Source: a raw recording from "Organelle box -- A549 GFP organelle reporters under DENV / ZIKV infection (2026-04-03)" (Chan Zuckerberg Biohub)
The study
Live human A549 lung adenocarcinoma cells, each well carrying one GFP-tagged organelle marker, were imaged in 3D every 6 h on a spinning-disk confocal in two uninfected wells, a dengue-virus well and a Zika-virus well.

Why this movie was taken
It is one of 9 fields from dengue well C6 with this marker, alongside 9 Zika (D6) and 17 uninfected (A6, B6) fields, made for comparison between conditions; it was not chosen for what it shows and may be uneventful. Left, grey: GFP-tagged MAP1LC3B, a marker for autophagosomes, as a maximum projection that may not span the cells' whole depth; shown reduced in size, gamma 0.7, fixed contrast, brightest parts can saturate. Right: label-free phase of the same field, one plane. 0.352 µm per pixel; no scale bar is described. Only 4 frames, at 0, 6, 12 and 18 h after the first; filming began a few hours after virus was added, exact delay and dose not given. No channel reports which cells are infected. Cells can move, divide or detach unseen between frames. No correction for bleaching, drift or focus was added. Fields of one well may overlap and are not independent replicates.

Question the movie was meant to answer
Do the distribution and brightness of the MAP1LC3B signal, and the cells' number and shape, change over 18 h in the dengue-virus well, and if so how?

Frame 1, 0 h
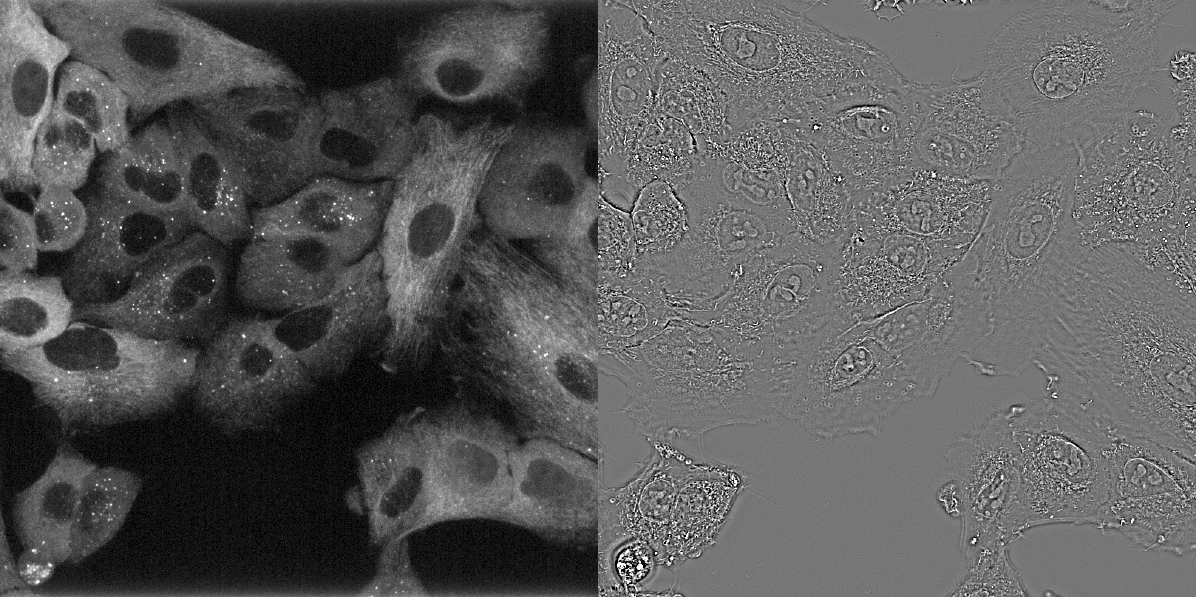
These A549 cells carry LC3B in two forms. Most is soluble LC3B-I in the cytosol. When autophagy is active, some is joined to phosphatidylethanolamine on forming autophagosomes, which then appear as puncta until they fuse with lysosomes. Puncta number therefore reflects formation minus clearance, and a static image cannot separate the two. In other work, dengue virus, which replicates on remodelled ER membranes, has been reported to induce autophagy, use it to mobilise lipid, and later alter its flux. This series asks whether LC3B and the cells shift over 18 h in the dengue well.

A few hours after virus addition, most cells look healthy: they are spread in a patchy sheet with open gaps, and phase shows intact nuclei with nucleoli. LC3B is mainly diffuse in the cytoplasm and weaker in nuclei. Some cells hold clusters of puncta, often near the nucleus, probably autophagosomes at basal turnover, while neighbours have few. The elongated central cell and the large one beside it show fine fibrous LC3B, perhaps from association with microtubules, which LC3 is known to bind. One small, rounded, vesicle-filled cell at the sheet's lower edge looks stressed or dying. Which cells are infected is unknown, so this variation cannot be assigned to dengue.

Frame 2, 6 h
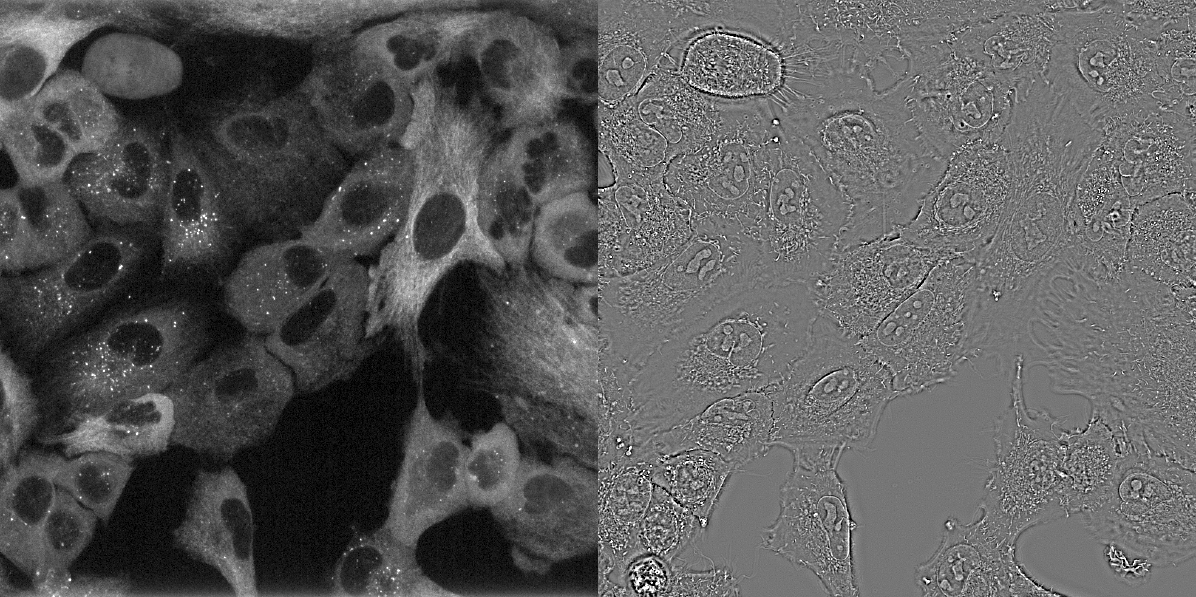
The sheet is still growing and moving, and cells are dividing. Near its upper edge one cell, probably the large spread one seen there before, has rounded into a smooth oval held by retraction fibres in phase. LC3B fills it evenly, with no dark nucleus and few puncta, which fits mitosis: once the nuclear envelope breaks down, cytosolic LC3B mixes through the cell. Mitotic cells also hold fewer LC3 puncta in other work, although flux can continue (PMC5129964). At lower right, two compact cells now abut across a narrow waist, with bright LC3B along the contact and grainy nuclei in phase, and are probably a recent daughter pair. Visible nuclei rise from about 28 to about 32, some perhaps by migration into the field.

Autophagy remains uneven. A few cells now carry denser juxtanuclear clusters of LC3B puncta, while adjacent cells stay almost wholly diffuse; bright puncta over the whole field hardly change in number, so this is a shift between cells rather than a general rise. Formation and clearance cannot be separated, and infection is unmarked. The central fibrous cell keeps its filamentous LC3B.

The rounded, vesicle-filled cell persists in phase, but its intensely bright LC3B puncta have faded to a dim, speckled patch. This supports the idea that it was dying, through leakage or degradation, unless part of it now lies outside the projection.

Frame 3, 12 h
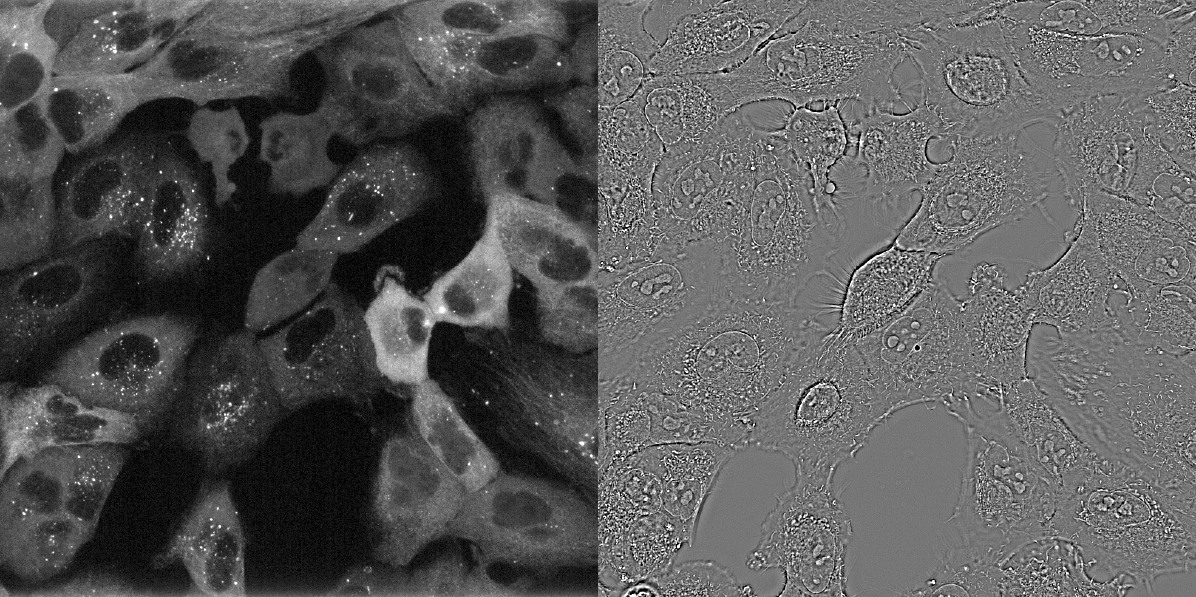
The central fibrous cell has probably divided. Near where it lay, two compact cells with similarly strong LC3B now meet at a narrow neck, with a bright LC3B spot on each side. This looks like late cytokinesis; in other cells autophagy helps remove midbody remnants after abscission (PMC7525647), but what these spots are is unknown. Mitosis itself fell between frames. The daughters' cytoplasm is smoother, as expected if dividing cells dismantle and rebuild their microtubule arrays, and the parent's retraction helps explain the new gap.

More divisions are probable. Two small, dim cells facing each other near the upper edge may be another recent pair. In the centre, a cell has drawn up into a compact body with retraction fibres in phase, smooth LC3B, hardly any puncta and only a faint nucleus, so it is probably rounding for mitosis. The lower-right pair has spread apart and regained clear nucleoli.

LC3B puncta have become more prominent in several cells, including the one above the daughters and one at the lower centre, while others stay diffuse; bright puncta per cell area rise about 1.4-fold over these 6 h. More autophagosome formation or slower clearance could explain this, and infected cells are unmarked. The large cell beside the daughters now shows only faint fibres and scattered puncta. Bleaching cannot account for that, since typical cell brightness fell only about 6%; its body has probably moved beyond the field, leaving a thin margin.

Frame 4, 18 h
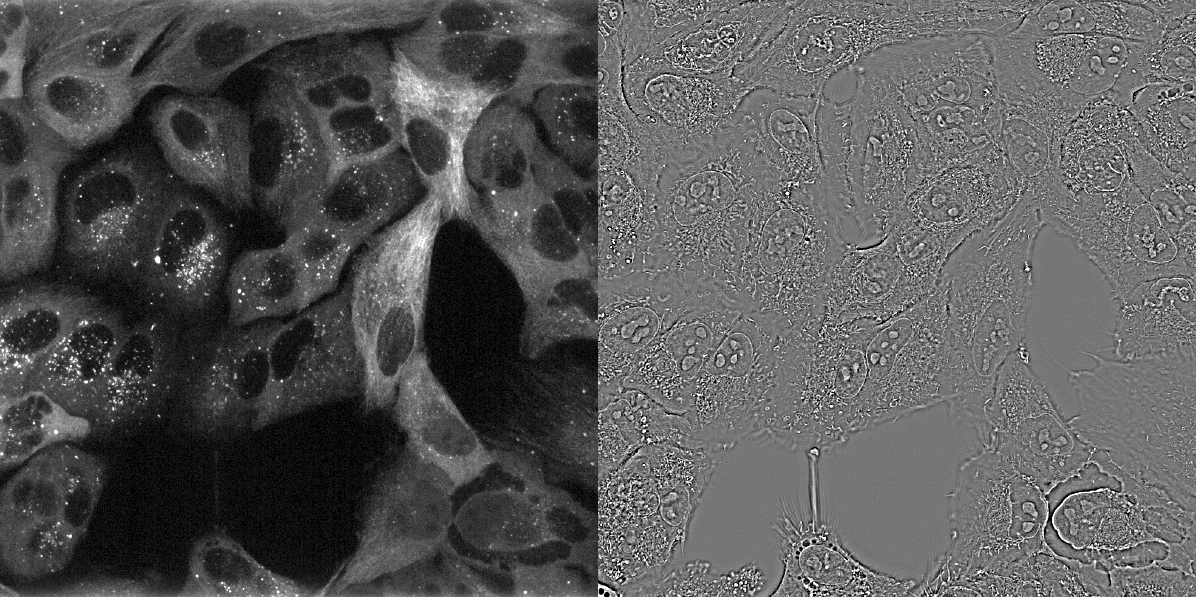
The daughters of the fibrous cell have spread and rebuilt fine, fibrous LC3B, which fits microtubule arrays reassembling after division. The bright spots at their neck have gone, so abscission has probably occurred, although the cells still touch. The compact central cell that had almost no puncta has probably divided too: two small nuclei now lie in its place, with puncta around them, which fits autophagosomes returning after mitosis. The dim pair near the upper edge has spread, gained puncta and helped to close the gap there. The cell at the bottom has pulled away, leaving a thin tether to the sheet, and round droplets or vacuoles now surround its nucleus in phase. At lower right, a cell has drawn in its margins, either before mitosis or from stress.

Dense LC3B clusters are now most prominent in several left-hand cells, including around two nuclei where one cell with a single nucleus sat, perhaps after division. Many others remain mainly diffuse. Bright puncta per cell area are up about 1.5-fold since 12 h and 2.1-fold over 18 h, while visible nuclei reach about 39, with no widespread rounding.

A second field of this dengue well rises about 1.8-fold, whereas four uninfected fields change 0.7- to 1.3-fold. The rise is therefore not simply what time in culture does, and dengue is a plausible cause. It remains unproven: this is one well, infection and flux are unmeasured, and some uninfected cells also carry dense clusters.

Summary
LC3B exists as a soluble cytosolic pool and a lipidated form on autophagosomes, so puncta number reflects autophagosome formation minus clearance. At 0 h most A549 cells were spread, with diffuse LC3B and variable puncta; one vesicle-filled cell was probably dying, and by 6 h its bright LC3B had faded. The sheet kept moving and probably dividing: at 6 h a smooth oval cell was probably mitotic and a pair at lower right probably newly divided; by 12 h the bright fibrous cell had apparently become two cells joined by a narrow neck, while a central cell had drawn up and lost its puncta. By 18 h the fibrous cell's daughters had spread and regained fibrous LC3B, probably along rebuilt microtubules, and two nuclei with puncta lay in the central cell's place. Meanwhile bright puncta per cell area stayed level to 6 h, then rose to about 2.1 times the starting value by 18 h, mostly in a subset of cells with dense juxtanuclear clusters, while neighbours stayed mainly diffuse.

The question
Partly answered. LC3B distribution changes: bright puncta per cell area rise about 1.4-fold from 6 to 12 h and 1.5-fold from 12 to 18 h, without a uniform switch. A second dengue field rises about 1.8-fold over 18 h; four uninfected fields from two wells change 0.7- to 1.3-fold, although one of them reaches 1.8-fold when only brighter puncta are counted. Overall brightness changes little: the typical cell signal falls about 12%, which bleaching or thinning could explain. Visible nuclei rise from about 28 to about 39 by eye, through division and cells entering the field, so there is no sign of net loss. Shape changes are local, from spreading, migration and probable division, with one cell retracted at lower right at 18 h and no widespread rounding. The contrast with uninfected fields makes a dengue effect on puncta plausible but not established: there is one dengue well, its fields may overlap, and infection and flux are unmeasured.

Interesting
1. Fibrous LC3B in a bright cell (0, 6 h) gives way to smoother signal in its probable daughters (12 h), then returns (18 h). LC3 is a microtubule-binding protein (PMC2843706) and may mark microtubules visibly when abundant. The pattern is clear; the cause is moderately likely. Test with a tubulin marker, nocodazole and a lipidation-deficient LC3B (G120A).

2. Bright LC3B spots flank the probable cytokinetic neck at 12 h and are absent at 18 h. They could be autophagosomes gathering near the midbody, or thickened cytoplasm at the neck. Confidence is low, from one pair. Image every few minutes with midbody and membrane markers, and compare G120A.

3. The late rise in puncta appears in both dengue fields examined but in none of four uninfected fields to the same extent, and it is concentrated in some cells. A left-hand cell, probably the same one, carries juxtanuclear puncta at 0 h and keeps them, denser, at 6, 12 and 18 h, so some clusters began early or reflect a lasting cell state such as slow lysosomal clearance. In other work dengue increases autophagosome accumulation (PMC8175637). Confidence is moderate for the rise, low for cause. Track cells more often with tandem RFP-GFP-LC3B and bafilomycin, stain dengue NS3 or dsRNA afterwards, and repeat in more wells.

